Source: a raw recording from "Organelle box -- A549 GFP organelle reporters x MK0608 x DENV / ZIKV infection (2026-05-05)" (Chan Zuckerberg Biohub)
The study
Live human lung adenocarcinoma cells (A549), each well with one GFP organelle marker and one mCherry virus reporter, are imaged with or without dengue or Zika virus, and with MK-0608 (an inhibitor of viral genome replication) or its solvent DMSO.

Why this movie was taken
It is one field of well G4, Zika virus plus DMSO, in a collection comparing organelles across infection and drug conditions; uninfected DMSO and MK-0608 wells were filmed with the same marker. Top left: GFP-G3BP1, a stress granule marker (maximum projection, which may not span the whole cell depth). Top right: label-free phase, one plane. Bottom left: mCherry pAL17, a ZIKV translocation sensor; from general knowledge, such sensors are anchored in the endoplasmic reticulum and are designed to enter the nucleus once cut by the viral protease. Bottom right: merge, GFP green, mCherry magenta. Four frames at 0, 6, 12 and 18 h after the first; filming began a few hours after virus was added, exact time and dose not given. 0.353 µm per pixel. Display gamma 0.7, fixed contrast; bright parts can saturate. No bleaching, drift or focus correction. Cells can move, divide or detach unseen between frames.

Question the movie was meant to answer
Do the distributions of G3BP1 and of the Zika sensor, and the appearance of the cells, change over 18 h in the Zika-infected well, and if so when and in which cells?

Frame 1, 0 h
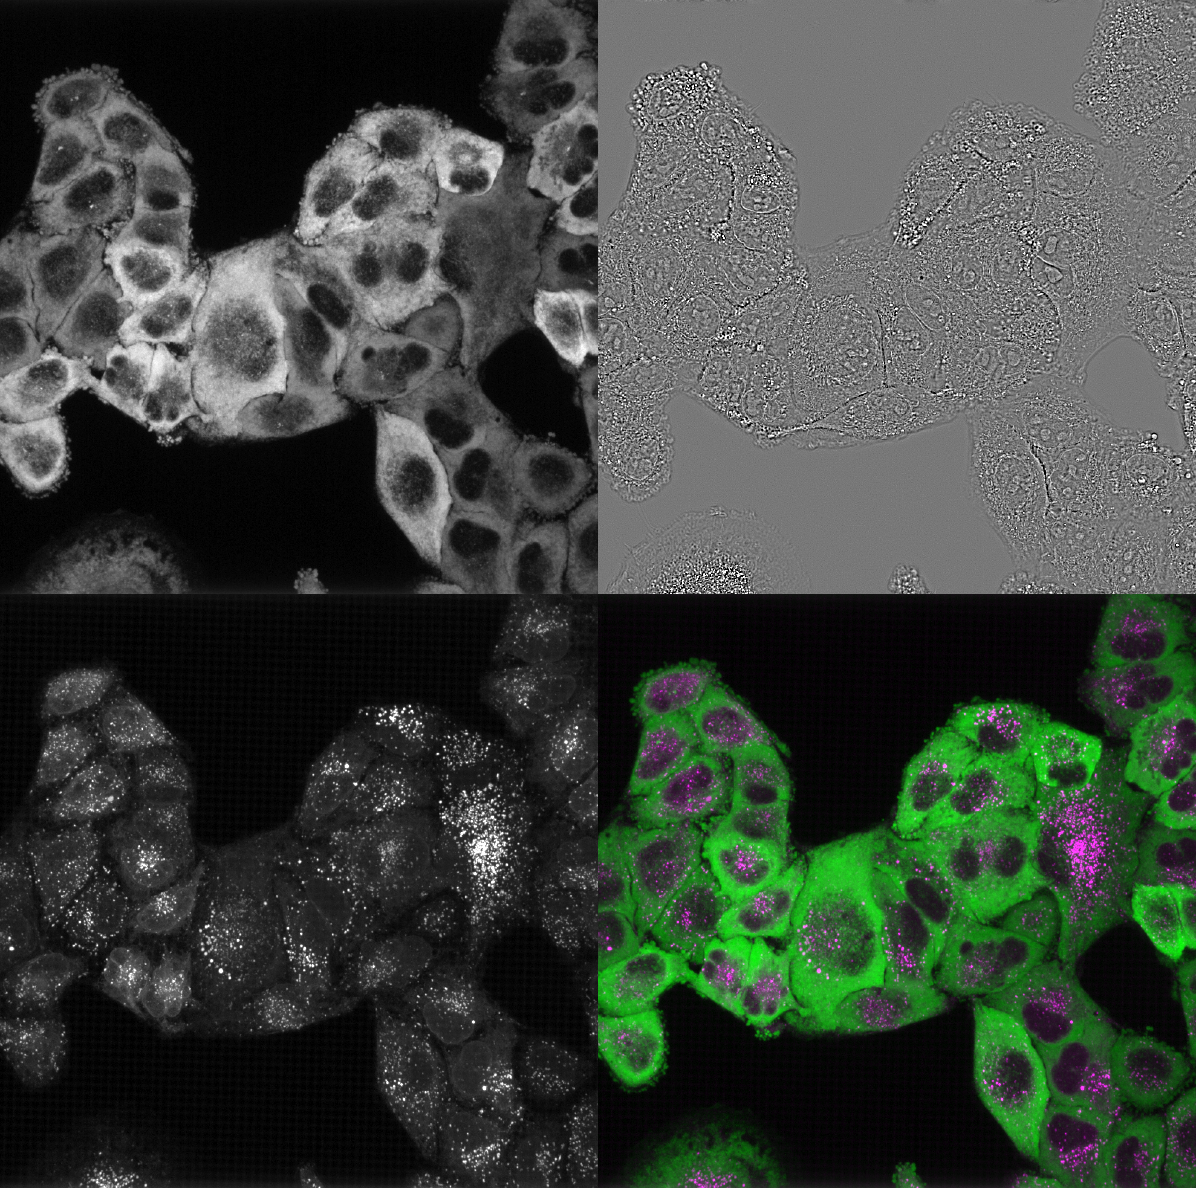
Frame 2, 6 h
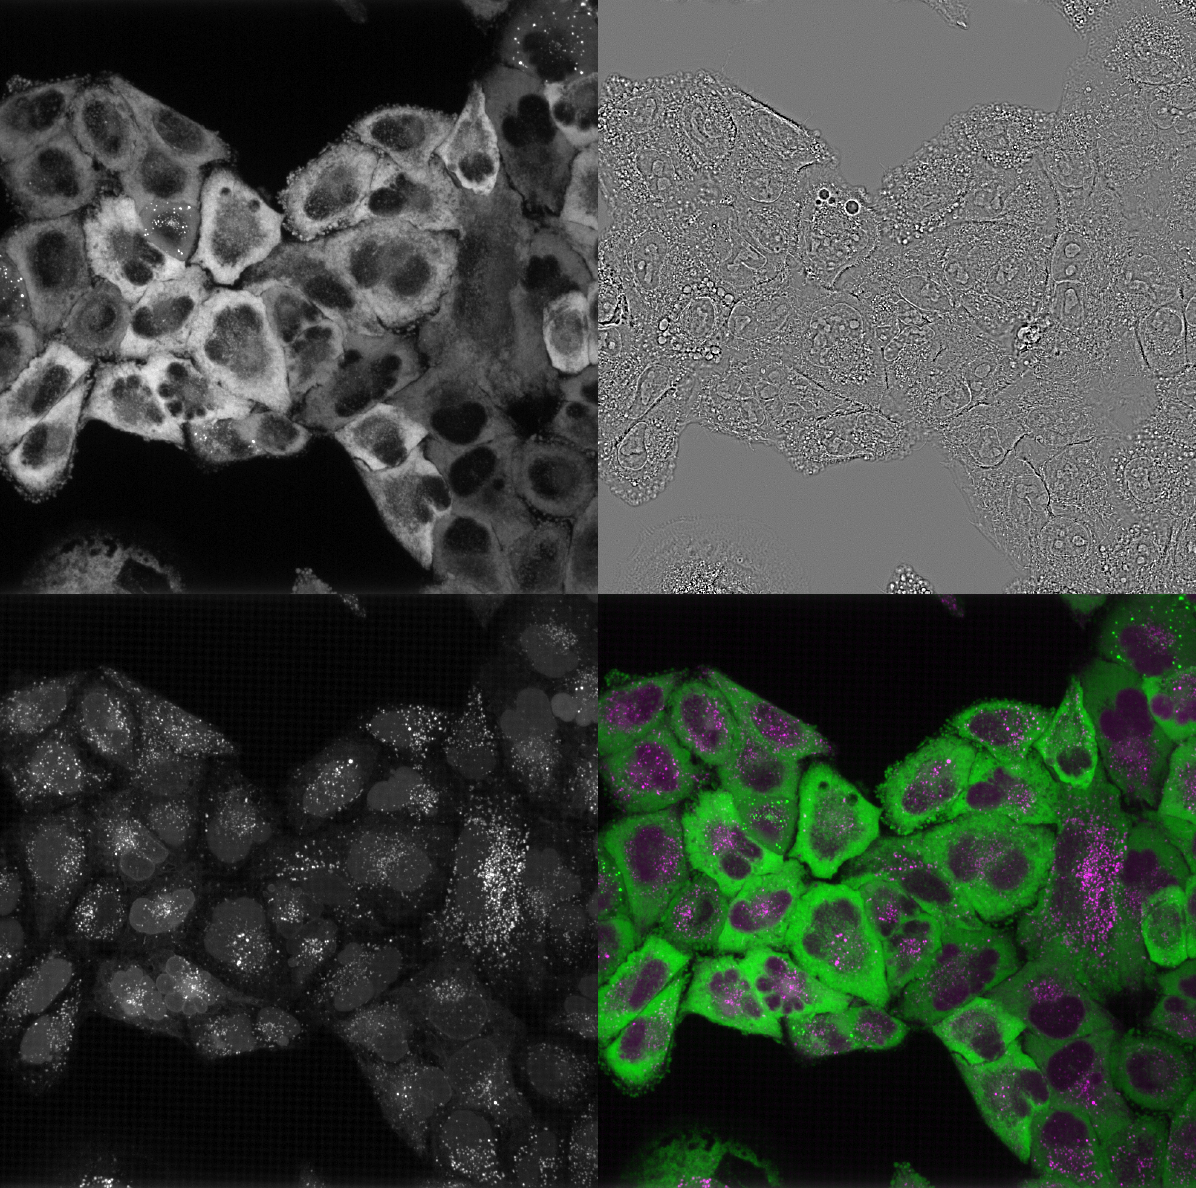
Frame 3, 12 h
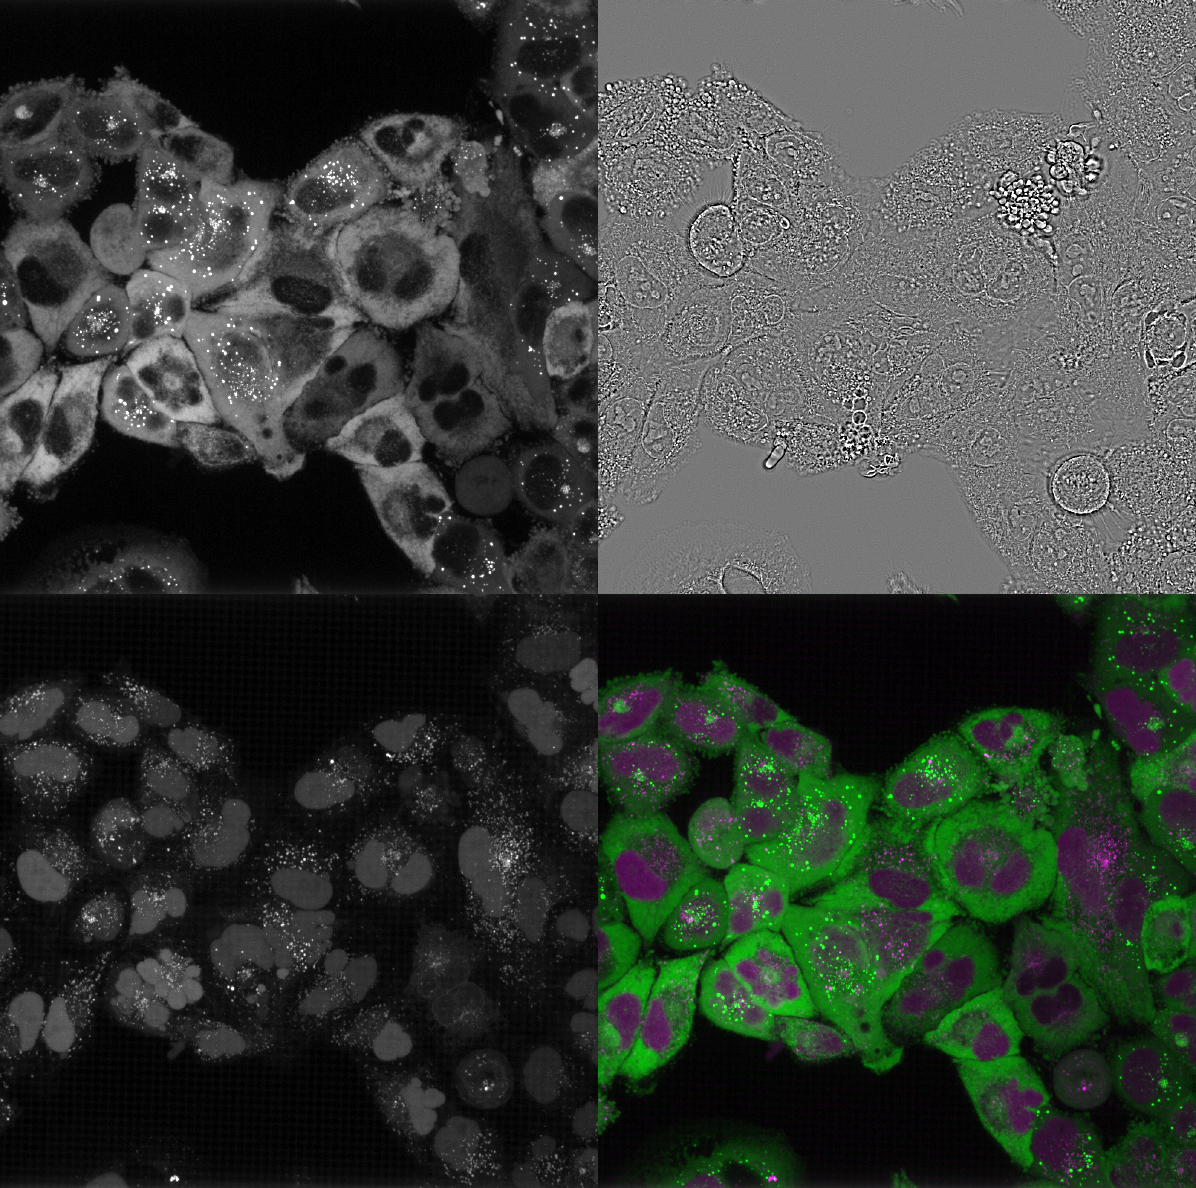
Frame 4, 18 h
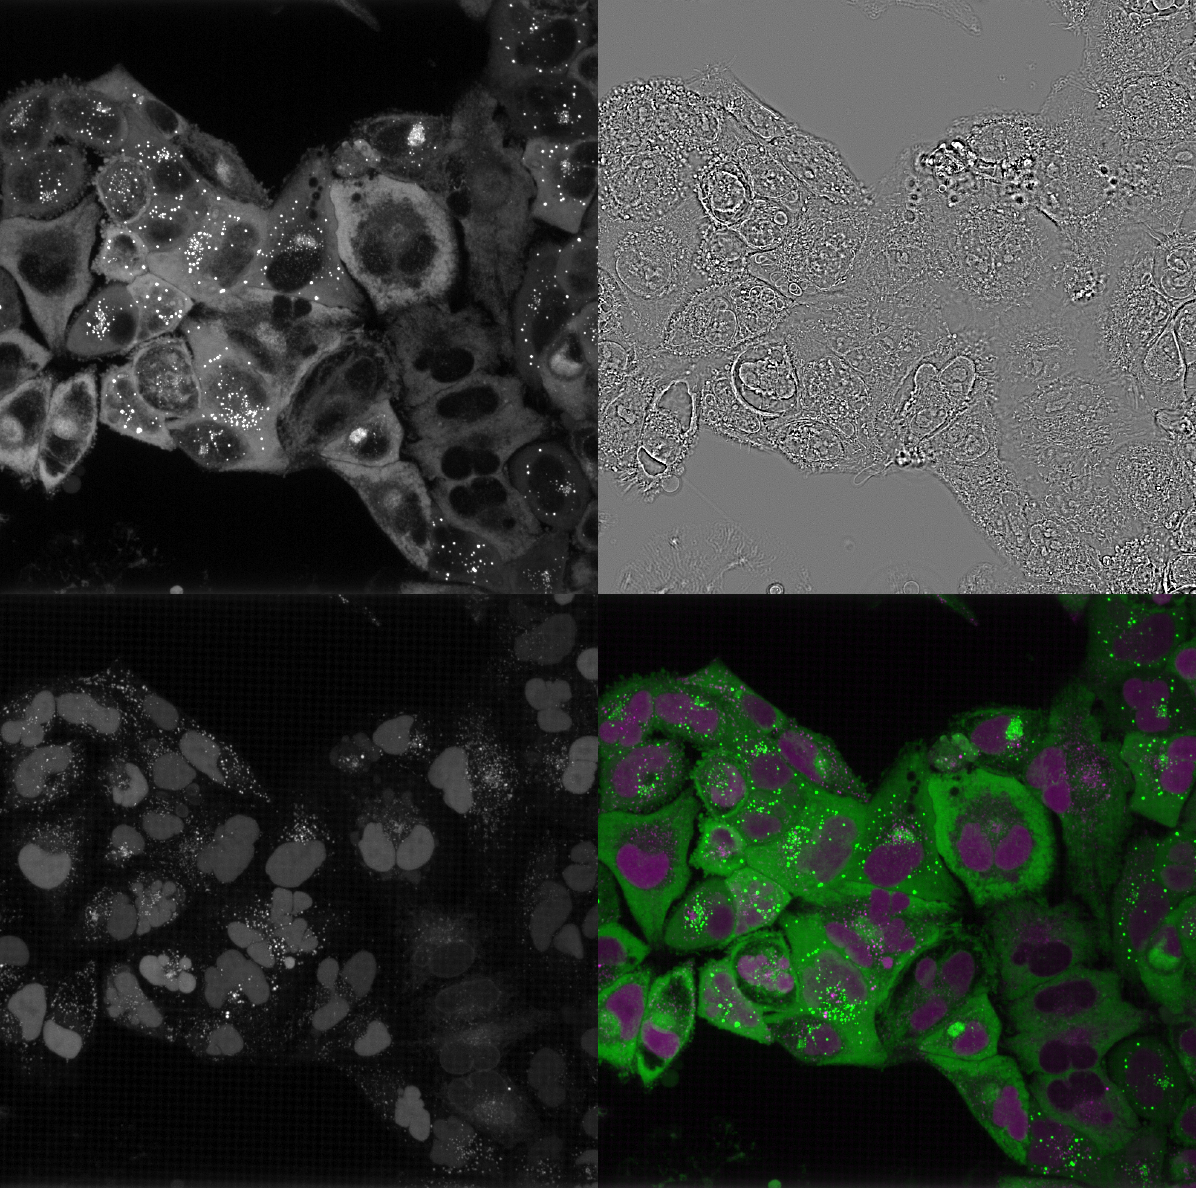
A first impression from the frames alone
Granule-bearing cells have smooth, even background G3BP1, while granule-free infected cells stay grainy with fuzzy borders. The remaining diffuse G3BP1 in cells with scattered granules looks homogeneous, and their free edges look smooth. Granule-free cells, including ones with strong nuclear sensor, keep a mottled cytoplasm and a fringe of small protrusions. The few granule cells at 6 h already look smooth. This would be a change of the whole cytoplasm, beyond the bright dots. Possible causes are loss of the mRNA that holds G3BP1 in a textured network (for example RNase L decay), reorganised ER, or a flatter cell with fewer surface folds. If it precedes granules it could predict which cells respond. The judgement is by eye and has not been quantified; flat cells in a maximum projection look smoother anyway.

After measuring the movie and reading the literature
Dotted infected cells have smoother background G3BP1
In one well of Zika-infected lung cells, most measured cells with many small dots of the protein G3BP1 (31 of 41, against 6 of 37 without dots) had less grain in the rest of that protein, but the cause is untested, the smoothness was not shown to come before the dots, and cell edges were not measurably smoother.

First, what is missing or failed. No RNA stain, RNase L knockout, free-GFP marker or single slice exists here, so the cause is untested. Smooth edges were not confirmed, smoothing was not seen to come first, and position-matched cells did not smooth more than their controls.

What is seen is a difference between cells. After undoing the display gamma, masking dots and correcting for brightness against uninfected cells, 31 of 41 granule cell-frames in three fields of one Zika well had less than 0.80 of the expected grain in the remaining G3BP1, against 6 of 37 without granules. Medians in the main movie are 0.66 v 0.99 at 12 h and 0.61 v 0.98 at 18 h; at fixed brightness the ratio is 0.73. I placed these regions by hand knowing the classes. Automatic patches agree in all three fields at 18 h, but show no difference in two of three at 12 h and point the other way at 6 h on very few patches. The effect is real at 18 h; its size earlier is uncertain.

The edge claim fails: tortuosity is 1.26 with dots and 1.24 without, and upper-left dotted cells are plainly fringed. For timing, nine cells that later gained dots were as grainy at 6 h as four that did not (1.10 v 1.12). From 6 to 12 h seven of eight dotted pairs fell, but so did three of three controls by a similar amount.

Active RNase L in A549 cells is known to make small round G3BP1 bodies (PMC7008361) and to shift G3BP1 into the nucleus while cytoplasmic RNA is lost (PMC9651596). I tested the shift: nuclear relative to cytoplasmic G3BP1 is 0.31 in dotted cells and 0.17 in others, in the same direction in six of six movie-frames. This favours RNase L activity in dotted cells. It does not show that lost mRNA causes smoothness.

The projection could have produced part or all of it. A maximum over more cell-filled slices smooths both texture and pixel noise, and pixel-scale variation does fall; it could also raise apparent nuclear signal. Rounded, mitotic-looking cells without dots are as smooth in 6 of 7 cases, three of them uninfected. Unchanged phase texture argues against plain rounding but not against thickness.

The record carries no paper. Dots, cell-to-cell heterogeneity and nuclear shift are already known; only the lower grain of the remaining G3BP1 was not found in print.

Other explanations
1. Cell thickness or rounding plus maximum projection (about 35%). For: rounded cells are as smooth (6/7); a maximum over more cell-filled slices lowers noise as well as texture, and all bands fall about 20-28%; overlying cytoplasm could also raise apparent nuclear signal. Against: phase texture does not differ between classes although rounded cells stand out; many smooth granule cells look spread. Thickness is not measurable here.
2. Translation arrest by PKR with polysome loss, without RNA decay (about 15%). For: would also free G3BP1. Against: in A549 the published RNase L route gives small dots, and the nuclear rise is reported as RNase L-dependent.
3. ER or organelle reorganisation by the virus (about 10%). Against: in the main movie, granule-free cells with strong nuclear sensor mostly remain textured.
4. Brightness or display artefact (about 5%). Against: survives linearisation and brightness matching.
ROI-selection bias adds to the effect size under any of these: automatic patches show no difference at 12 h in two of three fields, though the 18 h enrichment persists.

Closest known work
Nearest: PMC9651596 (opened at passages): A549 cells with active RNase L, marked by G3BP1 bodies, lose cytoplasmic poly(A) RNA and move G3BP1 and other RNA-binding proteins into the nucleus; PABPC1 shift also in dengue infection. Same: cell line, marker, responder and non-responder cells, nuclear shift. Differs: fixed cells, no Zika in the passages read, no texture of the remaining G3BP1 there. Left as new: only the lower grain of the non-granular pool, seen live in one Zika well.
PMC7008361 (opened at passages): small round G3BP1-positive RNase L-dependent bodies in A549 after poly(I:C), with live imaging; background texture not mentioned in passages read.
PMC8177694 (opened at passages): heterogeneous RNase L response among individual cells, including dengue; no G3BP1 texture in passages read.
PMC6613768 (opened at passages): Zika relocalises stress granule proteins in Huh7; G3BP1 diffuse in mock, co-localised with dsRNA in infection; no smoothing of the pool in passages read.
PMC9058542 (one passage): RNase L-driven RNA loss alters many RNP granules; no G3BP1 texture found.
PMC5225315 (searched inside): flavivirus translation repression uncoupled from stress responses; nothing on texture in the hits.
PMC13426940 (abstract opening only): RLB-like granules v stress granules in adenovirus mutants.

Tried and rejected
- First texture map dominated by cell borders; replaced by detrended disks.
- Lag-2 autocovariance as a noise-free texture measure: near zero for most cells after detrending, uninformative.
- Loose spot threshold also caught noise and centrosome-like dots in uninfected cells; stricter threshold in checks.
- Hand-placed nuclear/cytoplasmic ratio too scattered; replaced by sensor-based nuclear segmentation.
- Edge tortuosity as evidence for smooth edges: no difference.
- 6 h texture as predictor: no difference, 9 v 4 cells.
- Paired fall as evidence of change at granule onset: controls fall as much, 8 v 3 pairs.

